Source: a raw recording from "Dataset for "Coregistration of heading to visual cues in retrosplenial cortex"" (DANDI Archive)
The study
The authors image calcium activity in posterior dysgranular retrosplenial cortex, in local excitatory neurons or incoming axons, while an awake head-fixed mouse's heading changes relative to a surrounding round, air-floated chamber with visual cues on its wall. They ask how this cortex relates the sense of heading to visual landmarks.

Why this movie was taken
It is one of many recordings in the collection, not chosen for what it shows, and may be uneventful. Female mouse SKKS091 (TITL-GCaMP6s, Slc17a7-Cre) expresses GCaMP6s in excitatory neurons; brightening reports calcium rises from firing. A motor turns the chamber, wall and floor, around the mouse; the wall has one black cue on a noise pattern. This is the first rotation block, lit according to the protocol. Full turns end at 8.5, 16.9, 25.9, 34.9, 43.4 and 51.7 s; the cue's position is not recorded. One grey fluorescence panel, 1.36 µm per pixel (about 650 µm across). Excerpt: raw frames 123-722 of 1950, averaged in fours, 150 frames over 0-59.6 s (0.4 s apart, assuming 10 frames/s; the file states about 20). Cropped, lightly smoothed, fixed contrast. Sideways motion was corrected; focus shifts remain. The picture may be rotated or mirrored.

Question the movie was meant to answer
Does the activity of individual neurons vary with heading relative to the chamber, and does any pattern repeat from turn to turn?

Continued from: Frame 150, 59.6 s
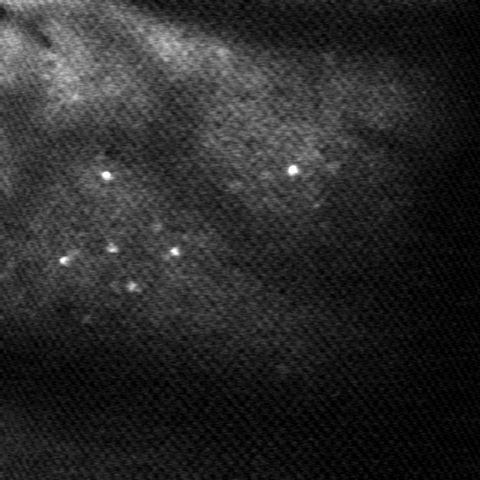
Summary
Retrosplenial excitatory neurons turn firing into calcium rises, which GCaMP6s reports with a delay and a slow decay. In other work, heading signals here run nearly in step with the anterior thalamus (PMC10932540). Here a small, changing group of neurons stands out from dim haze. One cell of the initial bright pair fades by 5.2 s; its partner stays bright to about 46 s, loses over half its signal at 47-51 s, and recovers. The far-side cell, bright at 0.0 s and quiet by 6 s, is active from 7 to 25 s, dips near 28 s, and returns. Its neighbour, recruited at 20.4 s, never falls back to rest; it dips at 35-38 and 48-54 s, and briefly near 57 s. An isolated ring-shaped neuron fires strongly from 21.6, 46.8 and 55.6 s. Field-wide brightness changes of about a tenth mimic small losses; a clear depth change appears only around 47-50 s, with slow recovery.

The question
Partly. Individual neurons clearly change activity during turns, but none responds in every turn. The ring neuron is the best candidate: its strong rises begin at 53%, 41% and 45% of the third, sixth and seventh turns, with a weak one at 64% of the fifth and none in the first, second and fourth. In another recording of the same field and mouse its activity did not follow heading the same way. The far-side neighbour is bright through most phases. As a group there is a weak pattern: 28 of 41 large calcium rises begin in the middle 40% of a turn, near a heading of 120°. Reliable, narrow tuning is not seen. Phases assume the stated frame rate.

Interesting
1. Large rises cluster near mid-turn, more than expected if each turn's timing were random (p about 0.005), and a second recording of this field leans the same way without being convincing. A shared response to one view is possible; so are arousal, stepping or brain movement locked to the turn. The choice of threshold was exploratory. Recording pupil and running, and repeating turns in darkness and with the cue moved, would test it.

2. The persistent cell of the initial pair is also bright in the other recording of this field, and shows no dark nucleus even when dim enough not to saturate. It could fire continuously, or carry sensor in its nucleus; nuclear-filled GCaMP6 cells respond weakly and decay slowly (PMC4846379). I am fairly confident of the persistence, not the explanation. A depth stack, a calcium-independent marker and targeted electrical recording would separate these.

3. The far-side source has two parts about 10 µm apart: at 29.6 s the part facing the neighbour brightens first, while at 46.0 s only the other does. Two touching neurons, or a soma and thick process, would mix signals and could hide tuning. I am fairly sure that it has two parts. Higher-magnification depth imaging and signal unmixing, followed by more turns, would resolve it.

